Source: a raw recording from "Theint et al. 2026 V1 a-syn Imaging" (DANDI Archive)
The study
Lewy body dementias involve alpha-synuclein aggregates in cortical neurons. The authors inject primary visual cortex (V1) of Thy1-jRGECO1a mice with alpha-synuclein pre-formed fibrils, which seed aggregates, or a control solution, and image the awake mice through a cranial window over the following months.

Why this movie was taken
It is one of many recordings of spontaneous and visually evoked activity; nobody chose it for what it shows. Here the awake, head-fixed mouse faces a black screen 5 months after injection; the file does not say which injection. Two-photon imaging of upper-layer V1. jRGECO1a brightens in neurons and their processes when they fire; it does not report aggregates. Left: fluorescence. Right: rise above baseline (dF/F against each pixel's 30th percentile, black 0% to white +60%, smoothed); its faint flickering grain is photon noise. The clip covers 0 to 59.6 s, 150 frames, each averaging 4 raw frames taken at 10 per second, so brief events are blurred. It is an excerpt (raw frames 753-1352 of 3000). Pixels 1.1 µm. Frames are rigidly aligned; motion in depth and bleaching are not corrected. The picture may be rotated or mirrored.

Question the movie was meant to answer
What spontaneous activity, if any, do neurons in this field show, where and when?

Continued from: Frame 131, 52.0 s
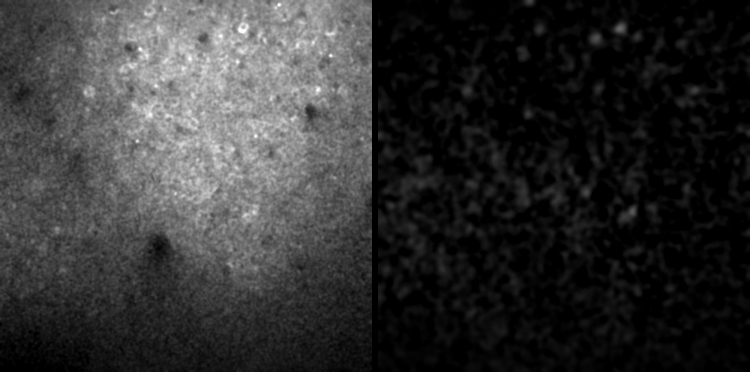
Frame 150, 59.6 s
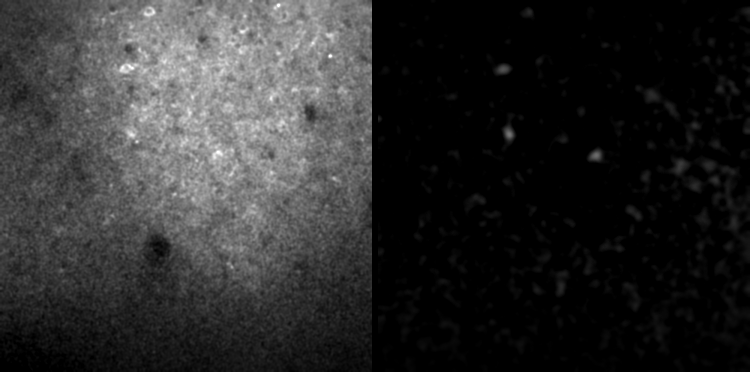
Shared input recovers unevenly, peaks in one co-activation, then withdraws from nearly the whole field before a few neurons fire again. At 52.8 to 53.2 s neuropil lifts by up to 10% toward one margin of the well-lit half and stays near or below baseline elsewhere, with only weak cell-body signals; by 54.4 s it has fallen. At 56.0 s neuropil is up to 17% above baseline, now strongest away from that margin. One neuron below the centre bursts to the top of the scale and is still bright at 56.4 s, with weaker cells near the edges. Elongated signal beside it may be dendrites or motion.

Neuropil then sinks to about 6 to 10% below baseline from 56.8 to 59.2 s, except in part of the dim region. The fine cell pattern shifts modestly with it, so reduced drive and depth movement probably both contribute. A central neuron still fires at 58.8 s, and at 59.6 s it brightens again with two separated neurons, one of them weakly active at 53.2 s. Neuropil is below baseline both times.

Overall, spontaneous firing here is sparse and intermittent, with changing subsets that become more numerous when shared input is higher. With the injection unknown, nothing here can be attributed to it.

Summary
Upper-layer V1 excitatory neurons, viewed through jRGECO1a calcium signals, fire sparsely while the mouse faces a black screen. Spikes let calcium in and brighten a cell, and it dims within a fraction of a second once firing stops (PMC6181368). Neuropil, the mesh of dendrites and axons, gives a rough readout of shared input, which is probably recurrent and arousal-linked. In other V1 recordings neuropil fluctuates coherently over at least 200 µm (PMC5519560).

Over the minute, neuropil repeatedly rose by about 6 to 13% and fell. Small groups of cells burst together at 8.8, 22.4 to 22.8, 26.4, 37.2 to 38.0 and 42.8 to 43.6 s, then dropped out at different times. Single neurons or pairs fired over low neuropil (10.8, 14.0, 28.0, 40.8, 42.4, 58.8 s), while some neuropil rises recruited few cells (25.2, 50.8 s). Most transients filled only one or two 0.4 s averages, although a few cells stayed raised longer (about 2 s at 3.6 to 5.6 s, 30.0 to 31.6 s, and one cell almost throughout 0 to 3.6 s), probably through continued spiking. Lulls came near 10.4 to 11.2, 40.4, 48.0 and 56.8 to 59.2 s; the deepest, 17.6 to 22.0 s, reached 13% below baseline and ended within 0.4 s.

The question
Neurons here do fire spontaneously: compact cell-body transients appear across the better-lit and central cortex, about 65 sites over the minute but no more than roughly six strongly active at once. The groups at 22.4 to 22.8, 37.6 and 43.2 s are the clearest. At 59.6 s three separated cells fire over low neuropil. No population-wide discharge or established travelling wave appeared.

Most swings are not a focus effect. Cells and vessel gaps keep the same pattern through them, and compact bright structures do not brighten in proportion to the neuropil, which argues against a change in illumination. The exceptions are 16.8 to 22.0 s and, more weakly, 56.4 to 59.6 s, with only slight changes near 24.4 and 28.4 s. Rates, exact order and true silence remain uncertain: averaging blurs brief bursts and dim margins could hide activity. Other recordings in this dataset show smaller and larger neuropil swings, and the injection is unknown, so the movie cannot show any effect of it.

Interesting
1. The two deepest lulls coincide with the only marked changes in focal plane. The change begins at 16.8 s and is present at 17.2 s while neuropil is still raised, and it reverses at 22.4 s as activity returns. A change in posture or arousal could move the brain and quiet the cortex together, or the shift could exaggerate the trough. I am fairly sure of the association, not its cause. Volumetric imaging with a calcium-insensitive marker, pupil and running records would separate them.

2. Somatic firing and neuropil are related but not locked. Strongly active sites average about 0.6 per frame when neuropil is in its lowest third and 2.9 in its highest, with no lead of either at 0.4 s resolution, yet single cells fire without it (28.0, 42.4 s) and it rises without them (25.2 s). Subthreshold shared input plus private or local drive could produce this. Confidence is moderate. Faster imaging with simultaneous electrophysiology would test it.

3. Neuropil sometimes lifts on one side only. The same margin of the well-lit area leads at 4.8, 36.0 to 36.4 and 52.8 to 53.2 s, by up to 14% against near zero elsewhere, while the opposite side leads at 24.8 to 25.2 and 56.0 s. Regionally biased input is plausible, because the cell pattern does not shift at most of these times. Confidence in the cause is low. Faster wide-field imaging, followed by axonal imaging of candidate inputs, would help.

